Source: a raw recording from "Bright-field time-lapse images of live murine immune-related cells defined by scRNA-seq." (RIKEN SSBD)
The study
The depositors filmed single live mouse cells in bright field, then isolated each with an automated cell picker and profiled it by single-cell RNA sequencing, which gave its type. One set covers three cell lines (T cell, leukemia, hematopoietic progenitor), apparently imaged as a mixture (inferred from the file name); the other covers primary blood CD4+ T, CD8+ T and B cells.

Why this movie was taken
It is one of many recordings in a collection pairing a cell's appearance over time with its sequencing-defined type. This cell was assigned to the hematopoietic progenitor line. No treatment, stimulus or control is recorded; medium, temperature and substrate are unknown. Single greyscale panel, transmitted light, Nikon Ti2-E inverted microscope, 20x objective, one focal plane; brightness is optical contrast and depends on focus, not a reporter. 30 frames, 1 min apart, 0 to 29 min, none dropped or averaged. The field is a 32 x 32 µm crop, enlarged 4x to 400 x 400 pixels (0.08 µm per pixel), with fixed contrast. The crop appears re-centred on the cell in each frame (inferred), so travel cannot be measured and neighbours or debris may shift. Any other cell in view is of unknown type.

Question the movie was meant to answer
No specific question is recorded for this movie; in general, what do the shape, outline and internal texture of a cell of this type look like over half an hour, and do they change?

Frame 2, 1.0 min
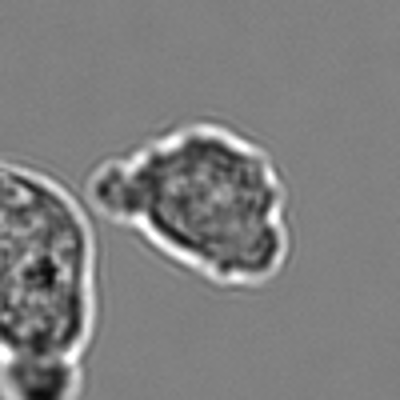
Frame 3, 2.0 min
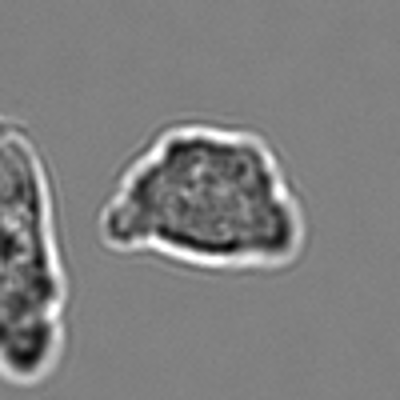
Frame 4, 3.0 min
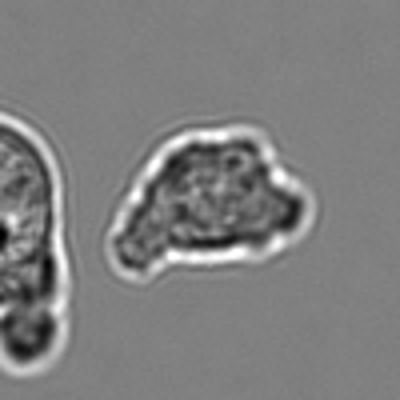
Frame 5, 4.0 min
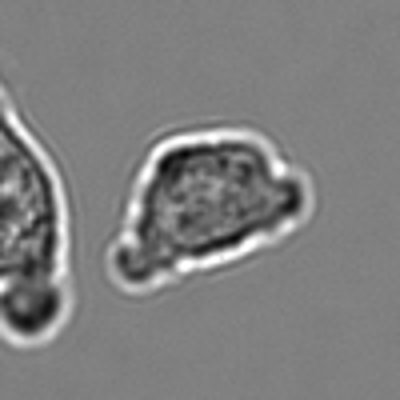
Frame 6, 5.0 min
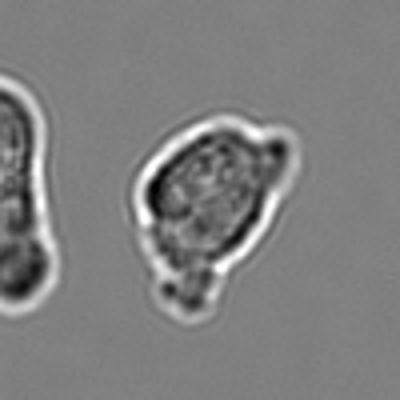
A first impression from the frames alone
The two cells separate by steady directed motion along the neighbour's long axis, with the neighbour's necked lobe trailing. Seen: re-centring hides absolute travel, but the neighbour is a reference. Its end lobe and, while visible, its opposite rounded end shift in the same direction past the progenitor in nearly every frame. By eye this is about 14 µm from 1 to 10 min, roughly 1.5 µm per min, mostly sideways to the gap. The notes recorded only gap width. Known: crawling leukocytes often carry a constricted uropod behind. Inference: if the neighbour moves, it crawls with its lobe as a tail. If the progenitor moves, it goes the opposite way, and from about 5 to 10 min its ruffled process points broadly along its travel and would be a front. Either reading adds directed motion the notes called hidden or not evident.

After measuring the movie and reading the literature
Neighbouring cell's lobed tail really moves away
Faint texture in the dish background lets us undo the re-centring of the movie: the rear end of the larger neighbour, with its pinched-off lobe, really moves off at about 1 micrometre per minute, most simply a white blood cell crawling with its tail behind, although its front is out of view and could be staying put.

A crawling white blood cell often carries a narrow tail, the uropod, at its back. The first reader saw a large neighbour slide past the progenitor with a pinched lobe at one end and proposed that one of the two crawled. The movie is re-centred on the progenitor, so who moved was unknown.

The relative movement is real in this 1 pair. Over frames 3-11 the lobe's lower edge shifts 12.2 µm in the crop, in the same direction in 8 of 8 steps but at uneven speed. The crop stays centred on the progenitor, so placement did not create it.

Who moved can be partly recovered. The empty background has a faint texture that shifts with the crop. Registering it works in 29 of 29 frame pairs, agrees between separate parts of the field in 22 of 22, closes loops to under 0.1 µm over 2-5 min and exceeds cross-movie matches. As a control, a large neighbour in plate5_46 moves only a few µm once corrected while that movie's target passes it by 23 µm. Enlargement and cropping are thus unlikely to explain the result, though cropping does hide the front of the cell.

In the background frame the lobe moves 7.3 µm up and 2.6 µm left, while the progenitor moves 3.1 µm down and 1.4 µm right. Opposite directions argue against shared drift. Texture in the neighbour's rear half moves with the lobe in 5 of 5 steps.

The test that crawling needs, advance of the front, cannot be made properly. The visible top moves 1.8 µm against 4.3 µm for the tail, and front-half texture matches poorly and moves up in only 1 of 5 steps. I hold crawling with the lobe as tail at about 60% and retraction of the rear at about 30%. Active force and uropod identity are untested.

The alternative reading fails: from 5 to 10 min the progenitor moves 2.1 µm net, 79 degrees off its process, with 2 of 5 steps within 45 degrees. Later it covers 17 µm in 6 min, largely broadside, then nearly stops; drift, rolling and crawling cannot be separated. Two of the 5 other movies show long near-straight tracks that could be drift.

No such pair recurs in the 5 movies opened. The record does not describe it, and no source paper was found. Tail-last movement of blood-lineage cells is established; PMC7010256 is nearest. This is probably ordinary biology in one cell of unknown type. The useful by-product is that these crops retain enough background to recover travel that the record treats as lost.

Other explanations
1. Rear retraction or shortening of the neighbour with a front that stays: about 30%. FOR: visible top moves less than the tail; front-half texture does not confirm advance. AGAINST: about 9 µm of rear movement in a cell with about 20 µm visible, at near-constant rate.
2. Both cells drift in one flow at different speeds: about 5%. AGAINST: opposite directions in the background frame, step correlation about 0 (few steps). A local swirl is not excluded.
3. Erratic crop placement or processing: about 2%. AGAINST: centred progenitor and background registration.
4. Progenitor does most of the moving with its process in front: about 3%. It supplies about 30% of the offset along the gap, and travel is not aligned with the process. FOR: in frames 4-7 it moves 2.4-2.6 µm down at 52 degrees to its lower end, so alignment is loose rather than absent.
5. Separate question, why the progenitor moves: drift or rolling versus crawling cannot be told. It covers 17 µm in frames 16-22 at 81 degrees to its mean axis, then nearly stops. plate4_25 and plate5_46 show near-straight tracks of 153 and 175 µm (straightness 0.96), which could be drift, but directions differ between movies.
6. Contact-triggered repulsion: one near-contact, no earlier frames; untested.

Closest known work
PMC7010256 (opened), nearest: time-lapse of chronic lymphocytic leukaemia cells; polarised cells have a front and a rear uropod, some spontaneously, and move faster than round ones; it says the same of human blood stem/progenitor cells. Same: lobe-behind movement of blood-lineage cells. Differs: human, markers, many tracked cells. Left as new: nothing biological; only this example in a mouse cell of unknown type.
PMC9763939 (opened): leukemic B-cell lines migrating with pronounced uropods under confinement. Same: shape. Differs: human, under agarose.
PMC2794375 (opened): flotillins gather in the uropod of primitive and mature blood cells on chemokine stimulation. Same: rear pole. Differs: stained, stimulated.
PMC5054523 (not opened, abstract): mouse EML progenitor line, migration rate raised by AML1/ETO. Same: mouse progenitor line. Differs: no tail described in the abstract.
PMC11355451 (not opened, abstract): frame alignment without added markers; related to the registration used here.

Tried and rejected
Single-threshold masks merged the two cells in frames 1-2, and a tighter one lost parts of the neighbour and clipped the progenitor; frames 1-2 are left out, and the 6.3 µm progenitor displacement printed for frames 1-4 in a check is discarded. The slopes labelled f3-7 in a check actually used later frames; the raw table is quoted instead. An earlier claim that the progenitor travelled 67-89 degrees off its axis used one frame's axis per window; a check replaces it (frames 4-7: 52 degrees, not 67). The top edge after frame 8 is only the lobe, and the frame 7 neck is an outlier. The lobe is partly outside the crop in frames 9-11, so the frames 3-8 rates (-1.16 bottom, -0.98 apex µm/min) are the safer ones. Long-lag registrations fail in plate4_25 and plate5_46, where crops stop overlapping; adjacent pairs hold in 29 of 29.

